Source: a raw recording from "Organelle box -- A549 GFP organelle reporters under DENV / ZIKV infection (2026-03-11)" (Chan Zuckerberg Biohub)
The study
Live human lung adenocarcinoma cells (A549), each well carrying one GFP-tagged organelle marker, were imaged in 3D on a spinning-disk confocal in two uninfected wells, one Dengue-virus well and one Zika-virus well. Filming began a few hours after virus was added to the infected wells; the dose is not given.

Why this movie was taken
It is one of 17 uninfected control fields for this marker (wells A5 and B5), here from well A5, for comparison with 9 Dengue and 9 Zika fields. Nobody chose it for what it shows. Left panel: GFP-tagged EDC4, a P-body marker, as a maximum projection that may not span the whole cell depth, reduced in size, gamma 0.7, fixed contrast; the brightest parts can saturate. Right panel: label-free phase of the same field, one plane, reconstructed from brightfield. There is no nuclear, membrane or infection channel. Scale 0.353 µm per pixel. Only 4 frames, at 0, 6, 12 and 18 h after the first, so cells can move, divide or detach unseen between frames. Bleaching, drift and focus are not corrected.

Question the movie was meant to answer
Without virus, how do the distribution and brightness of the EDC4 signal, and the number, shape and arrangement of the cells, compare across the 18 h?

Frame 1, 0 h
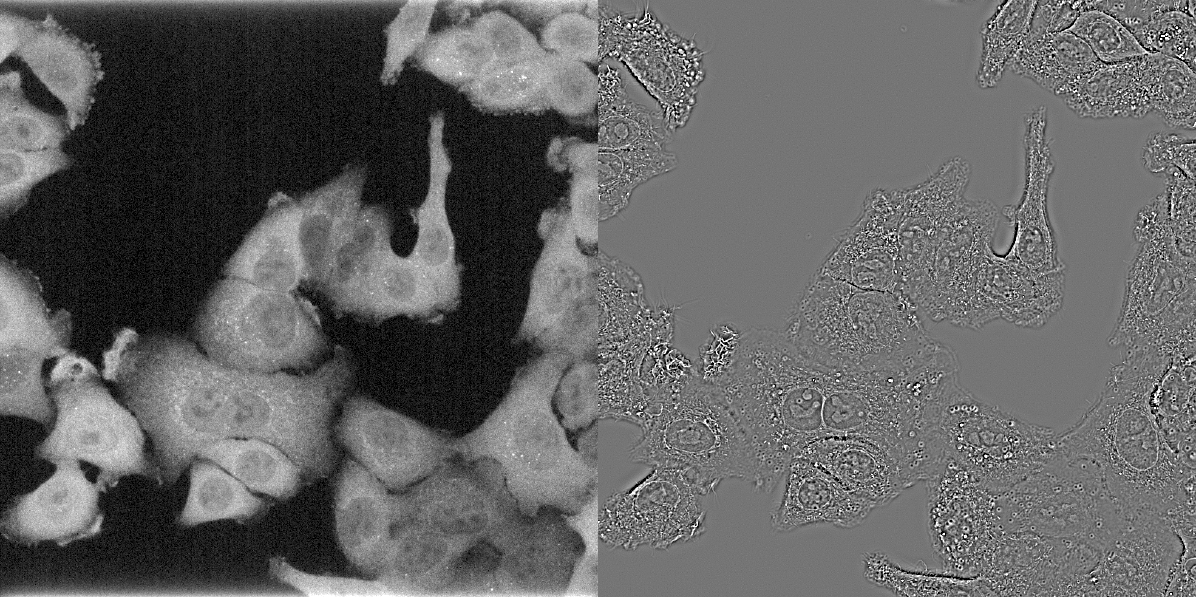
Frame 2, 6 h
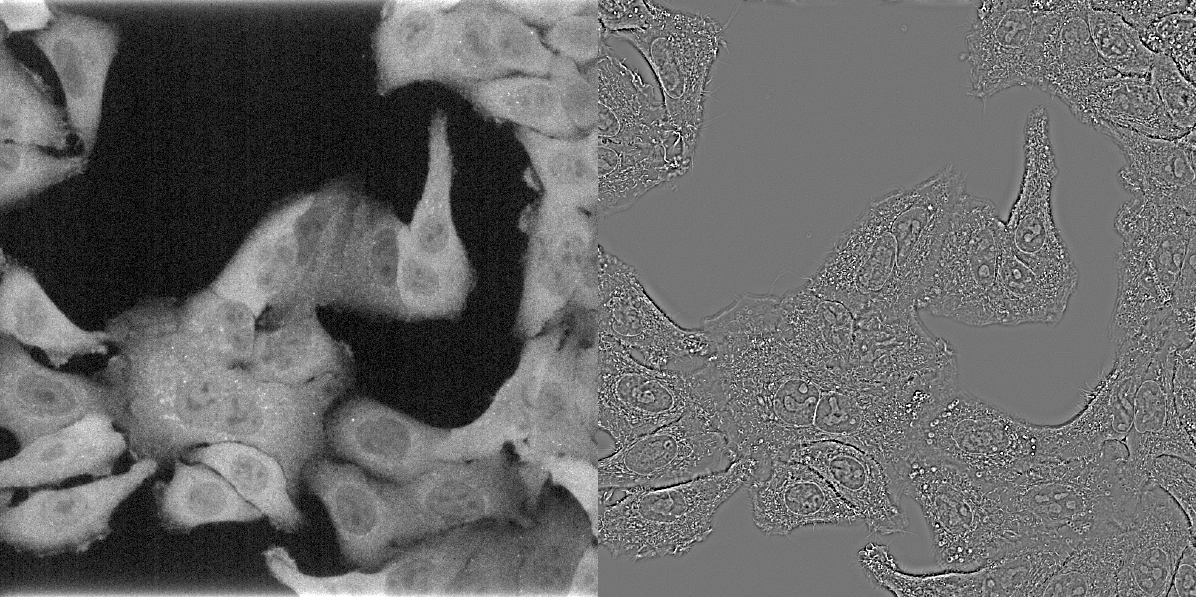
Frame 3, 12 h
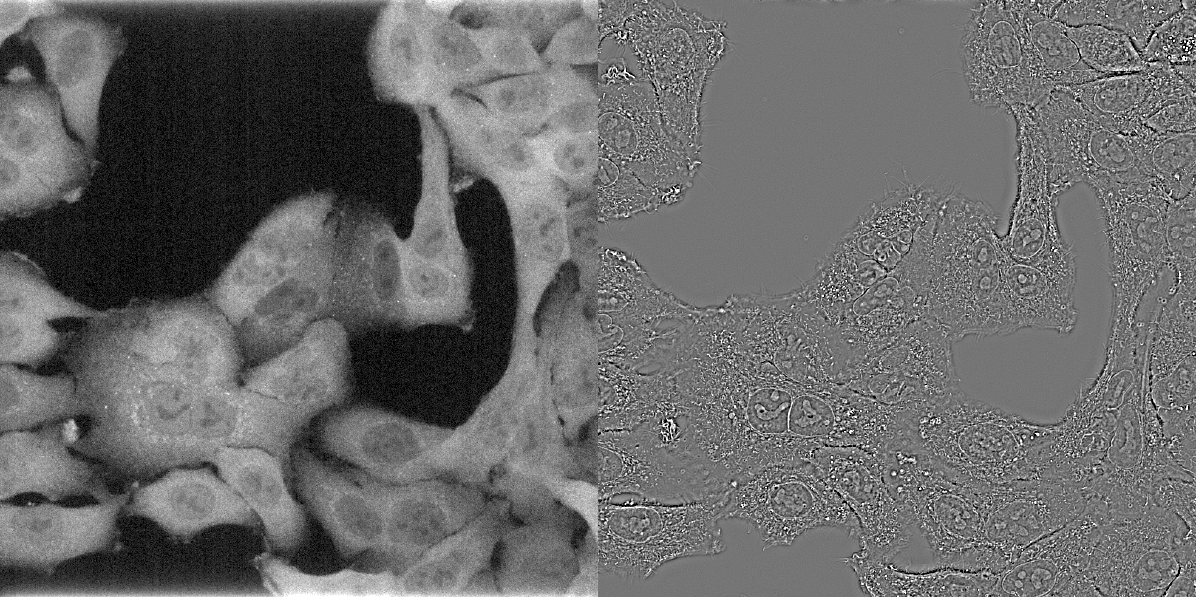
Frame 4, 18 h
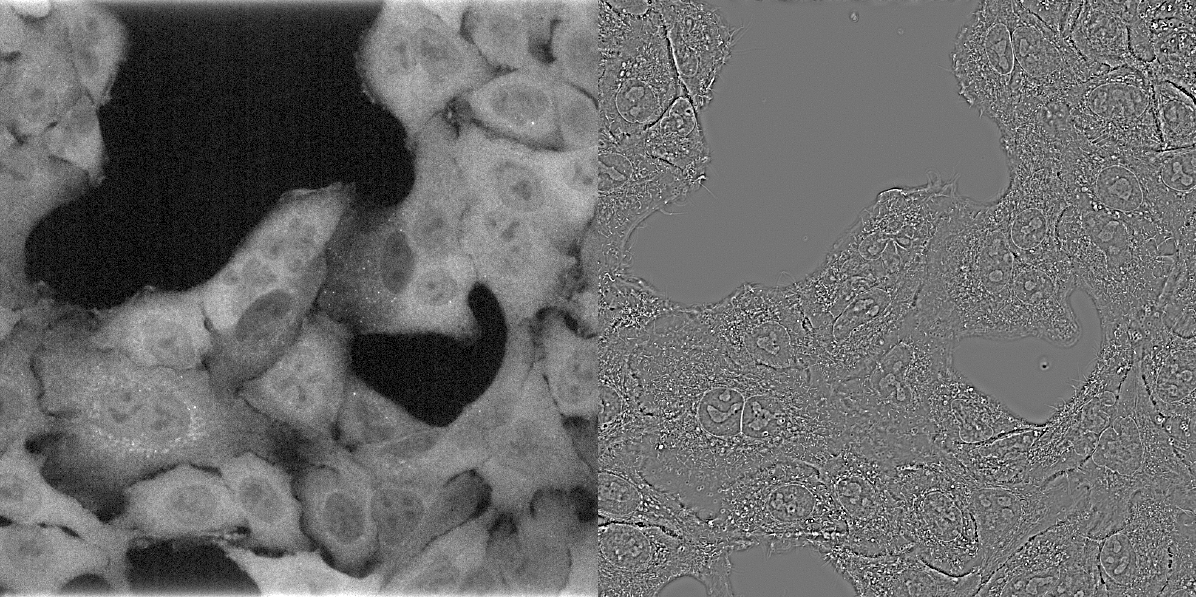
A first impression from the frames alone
Perinuclear EDC4 foci persist for 18 h and end up in an arc around one side of the nuclear pair. Seen: this cell holds many foci close to its nuclei in all four frames, while the other foci-rich cells lose theirs. The foci shift around the pair and at 18 h lie mainly in an arc along one side and below it, instead of scattering through a very wide cytoplasm. Known: P-bodies exchange components with a soluble pool, can contact ER and move along microtubules, and dissolve around mitosis in other human cells. Inference: a cell that does not enter mitosis may keep its P-body population for a long time, and perinuclear ER, the centrosome or locally repressed mRNA may hold it near the nuclei. Frames 6 h apart cannot tell whether the same foci survive or are continually replaced.

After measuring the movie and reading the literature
Faint specks stay near one cell's paired nuclei
In one large uninfected lung cell with two nuclei, weak bright specks of a P-body marker lie close to the nuclei at all four time points over 18 hours, but their identity is unproven, the final one-sided arc is not statistically firm, and of three similar cells counted elsewhere two lost most of their specks.

Most of what this finding needs could not be tested: there is no second P-body marker, no unlabelled control, no organelle marker and no fast imaging. What can be said concerns one cell at four times.

The cell is a wide, flat A549 cell with two nuclei pressed together, recognisable in every frame by its nucleoli, with no sign of division. Near its nuclei there are 19, 18, 22 and 23 bright specks at 0, 6, 12 and 18 h, against 3, 3, 7 and 0 dark spots as a noise control. They are weak: a stricter threshold passes only 5, 9, 12 and 18, with just 2 near the nuclei at 0 h, and a wider circle including nucleoli shows little excess over dark spots. 

Their density falls with distance from the nuclei in all frames. Against a rough thickness correction they are closer than chance in 4 of 4 frames, in 3 of 4 with a steeper correction and in 2 of 4 with the strict threshold. The projection stacks the thick cytoplasm around nuclei, so part of this may be geometry.

The arc is the weakest part. At 18 h 67% of the specks lie below the pair where 50% of the area lies, with p=0.23; no frame is significantly one-sided.

Does a cell that does not divide keep its P-bodies? This one kept its number. Of three comparison cells, two lost most (49 to 14, uninfected; 32 to 13, Zika well) and one held to 12 h then fell to about half (11, 9, 12, 6). None kept a steady number for 18 h, so not dividing is no sufficient reason. Tracking and division status rest on the eye.

Identity is open. The specks are dimmer than clear dots elsewhere, and lie on phase-bright grains, unlike the 96 dots of a Dengue-well cell. That would suit GFP or autofluorescence on lysosomes or mitochondria. But some clear dots also match phase, the match persists with specks masked, and 2-6% of ordinary cytoplasm discs match as well. It is a lead only.

The nearest paper opened shows P-bodies persisting through interphase and dissolving at mitosis in U2OS cells (PMC3534667); P-bodies tethered to ER (PMC10088059) and at the centrosome (PMC3179929) are also known. The record names no paper. What is left as new is a single weak example. The best reading is ordinary: faint specks in the organelle-rich cytoplasm around the nuclei of one flat cell.

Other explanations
1. GFP or autofluorescence on phase-dense organelles (lysosomes, mitochondria, lamellar bodies) instead of P-bodies: about 0.3, untested for want of an unlabelled control. FOR: foci sit on phase-bright points in 4 of 4 frames (p<0.001 against octant-matched positions); ring texture correlation r 0.38, 0.36, 0.32, 0.33; clear dots in the Dengue-well cell do not (96 foci, phase -0.2, s.e. 1.6) nor do the A5 round dots (10 foci, 4.3, s.e. 7.3); foci are dimmer. AGAINST: phase match is not unique: the B5 two-nucleus cell's dots give 10.1, s.e. 4.2, ZIKV_8 gives ring r 0.21, the four A5 dots tested in a check were also phase-bright (p=0.004), and r>0.32 occurs in 2-6% of equal-sized discs in four uninfected movies. The correlation remains with foci masked (0.24-0.35), so it belongs to the texture. Phase is one plane.
2. Active anchoring at perinuclear ER, Golgi or centrosome: about 0.1, untested. FOR: closer than the GFP-weighted null. AGAINST: no significant direction in any frame (p=0.16-0.95), whereas one centrosome predicts one cluster.
3. Noise only: about 0.02; ring bright counts 18-23 against dark counts 0-7.
4. Projection, focus and display: about 0.03 as sole cause. A maximum projection lifts single bright pixels and biases toward bright over dark maxima, stacks thick cytoplasm around the nuclei, and may omit depths; focus drift could make patches seem to shift around the pair. Gamma was undone before measuring; bleaching would lower counts, not hold them.

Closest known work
Nearest: PMC3534667 (opened in passages): GFP-Dcp1a in U2OS, 6-min frames for 14 h; P-bodies dissolve at mitosis and reassemble afterwards, and numbers rise through S phase and stay high until division. Same: P-bodies present through interphase in long live imaging. Differs: cell line, marker, and no perinuclear ring or two-nucleus cell in the passages read. Left as new: only one two-nucleus A549 cell with weak EDC4 foci near the nuclei at four time points.
PMC10088059 (opened in passages): many P-bodies are tethered to ER tubules in U-2 OS; ER shape affects P-body number. Same: a possible anchor. Differs: 2-min movies, ER labelled.
PMC3179929 (opened in passages): two GW/P bodies at the centrosome/basal body. Same: a juxtanuclear site. Differs: two bodies at one organelle.
PMC5987482 (search hit only, a check, not opened): CCHCR1 at P-bodies and centrosomes.

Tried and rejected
Phase overlap as proof that these are not P-bodies: rejected, because some clear dots and 2-6% of ordinary cytoplasm discs also match. The 60 px circle as a noise control: rejected, because nucleoli and borders supply dark spots; the ring was used instead. Brightness comparison at unequal thresholds in a check was replaced by one threshold in a check. The nuclear 99th percentiles in a check failed numerically and were not used. Moving window centres by up to 10 px leaves the comparisons unchanged (target 20-33 in all frames; the B5 cell 41-53 falling to 14-17). Infected versus uninfected was not compared: one movie per virus. Searches on P-body position, autofluorescence, EDC4 in A549 with flaviviruses, mitochondria and single-cell variation gave no direct match.

